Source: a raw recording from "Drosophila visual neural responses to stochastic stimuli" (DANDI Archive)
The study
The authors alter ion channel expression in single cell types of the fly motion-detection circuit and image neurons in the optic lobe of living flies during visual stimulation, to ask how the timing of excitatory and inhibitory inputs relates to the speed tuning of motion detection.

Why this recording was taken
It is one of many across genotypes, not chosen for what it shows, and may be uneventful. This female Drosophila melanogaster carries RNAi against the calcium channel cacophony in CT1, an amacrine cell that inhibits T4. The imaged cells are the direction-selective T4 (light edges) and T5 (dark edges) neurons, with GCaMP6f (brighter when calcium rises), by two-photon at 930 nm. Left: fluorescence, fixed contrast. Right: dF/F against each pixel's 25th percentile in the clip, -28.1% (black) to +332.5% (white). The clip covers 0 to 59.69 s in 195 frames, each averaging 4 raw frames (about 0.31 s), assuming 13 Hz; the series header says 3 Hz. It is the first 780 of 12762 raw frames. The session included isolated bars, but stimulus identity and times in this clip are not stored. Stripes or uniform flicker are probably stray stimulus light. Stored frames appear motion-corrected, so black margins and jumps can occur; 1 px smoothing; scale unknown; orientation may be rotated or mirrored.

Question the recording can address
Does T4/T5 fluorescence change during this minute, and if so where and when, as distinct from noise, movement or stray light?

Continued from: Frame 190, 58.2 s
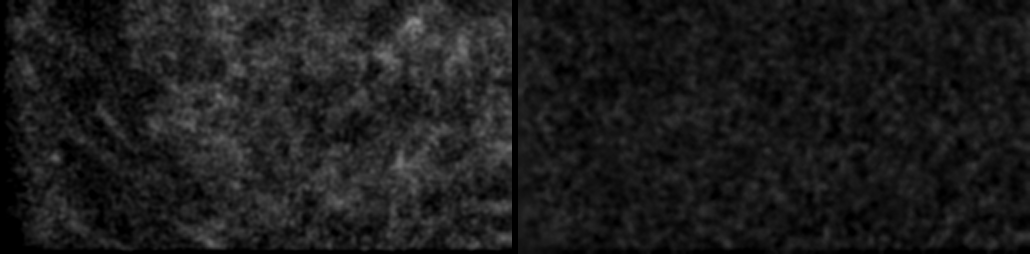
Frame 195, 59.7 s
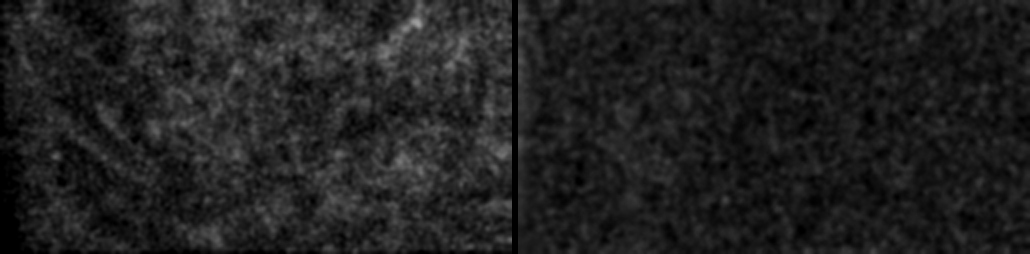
The T4/T5 neurons end the minute at resting calcium. No terminal rises above noise, including where the travelling fronts passed. At 59.7 s the oblique neurites sharpen and a compact bright profile in the neuropil draws out into a short process, both without a clear dF/F rise, so a slight depth shift is the likelier cause. From about 58.5 s the whole field begins to brighten slightly, a little more over the neurite-bearing zone, much as it did before the first response. This is probably stray light from a new stimulus, and the faint haze beside that zone is too weak to call a response.

Over the clip, then, T4/T5 calcium did change: two strong fronts, starting near 12 and 32.6 s, and two weak ones near 24.3 and 44.6 s, all moving through neighbouring terminals, with quiet between. The first two ran away from the neurite-bearing zone and the last two toward it. Their ordered spread and the return to baseline fit moving stimuli crossing retinotopic cells, though stimulus times are missing. Without those, or a matched control analysis, the effect of cacophony knockdown in CT1 on inhibition or speed tuning remains open.

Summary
T4 and T5 neurons turn the relative timing of signals from neighbouring points into direction-selective calcium responses to light and dark edges. In other work, CT1 contacts both T4 and T5, on the null side of their dendrites [PMC7069908]; here its cacophony knockdown should weaken CT1's release.

The imaged neurons mostly stayed near resting calcium, but four calcium fronts crossed them. From 11.7 to about 14.5 s a strong front passed through knobbly, probably axonal profiles away from the neurite-bearing zone, each group dimming as the next rose. From 24.3 to about 26.2 s a weaker front, about a third as high, ran the same way. From 32.6 to 34.8 s a second strong front ran the opposite way, toward that zone, and the curved band and oblique neurites joined late. From 44.6 to about 47.4 s a weak front followed in that same inward direction. Calcium then stayed at baseline to 59.7 s.

Ordered recruitment fits moving stimuli crossing retinotopic cells. Two other flies of the dataset, one of them a driver control without manipulation, have activity at similar times in their own clips, so the timing is probably set by the stimulus. Durations assume 13 Hz; at the header's 3 Hz they would be about four times longer.

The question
Largely answered. T4/T5 fluorescence clearly changed, strongly near 12-14 and 32.6-34.8 s and weakly near 24.3-26.2 and 44.6-47.4 s. At 13.5 and 32.9 s bright terminals lie along oblique strips. Successive neighbours rose and fell in order in all four responses while the rest of the neuropil mostly kept its quiet texture, which movement would not explain. A separate, even brightening of the field is probably stray stimulus light: it rises from about 9 s and fades at 21-26 s, returns with the third response and fades at 46-49 s. It adds nearly the same amount to dim and bright tissue, so it is not calcium. Movement did cause the streak at 6.8-8.9 s, and small depth shifts probably shaped many single-neurite changes at rest. The frames at 0.0 and 59.7 s show the quiet baseline. The movie cannot identify the stimulus, separate T4 from T5, or show an effect of CT1 knockdown.

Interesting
1. The fronts moving away and toward the neurite-bearing zone use parallel strips that lie side by side (13.5 and 33.2 s), offset by about a strip's width, whereas the tissue drifted far less. The two outward fronts largely share one strip; the weak inward front overlaps the other only partly. Because opposite preferred directions occupy adjacent lobula plate layers, each direction may have driven a different layer. Confidence is moderate. Test: map direction preference per pixel with opposite moving edges and a structural layer marker.

2. Strong fronts came as the stray light rose and weak ones, in the same direction, around the time it fell, about 12 s later each time. A wide bright bar could do this: its bright leading edge would drive T4 and its dark trailing edge T5. Confidence is low to moderate, with only two pairs and no stored stimulus. Adaptation or weaker T5 expression are alternatives. Test: align the full recording to logged stimuli and present light and dark edges separately.

3. The curved band joined early in the strong outward front and late in the strong inward one (12.3 and 34.2 s), with neurites showing dF/F at 34.2-34.5 s, but was silent or nearly so in the weak fronts. If those are dark-edge responses, the band could be T4 dendrites in the medulla and the neurites their axons to the lobula plate. Confidence is moderate for the timing, low for the identity. Test: express GCaMP in T4 or T5 alone, with a calcium-insensitive fluorophore to correct for movement.

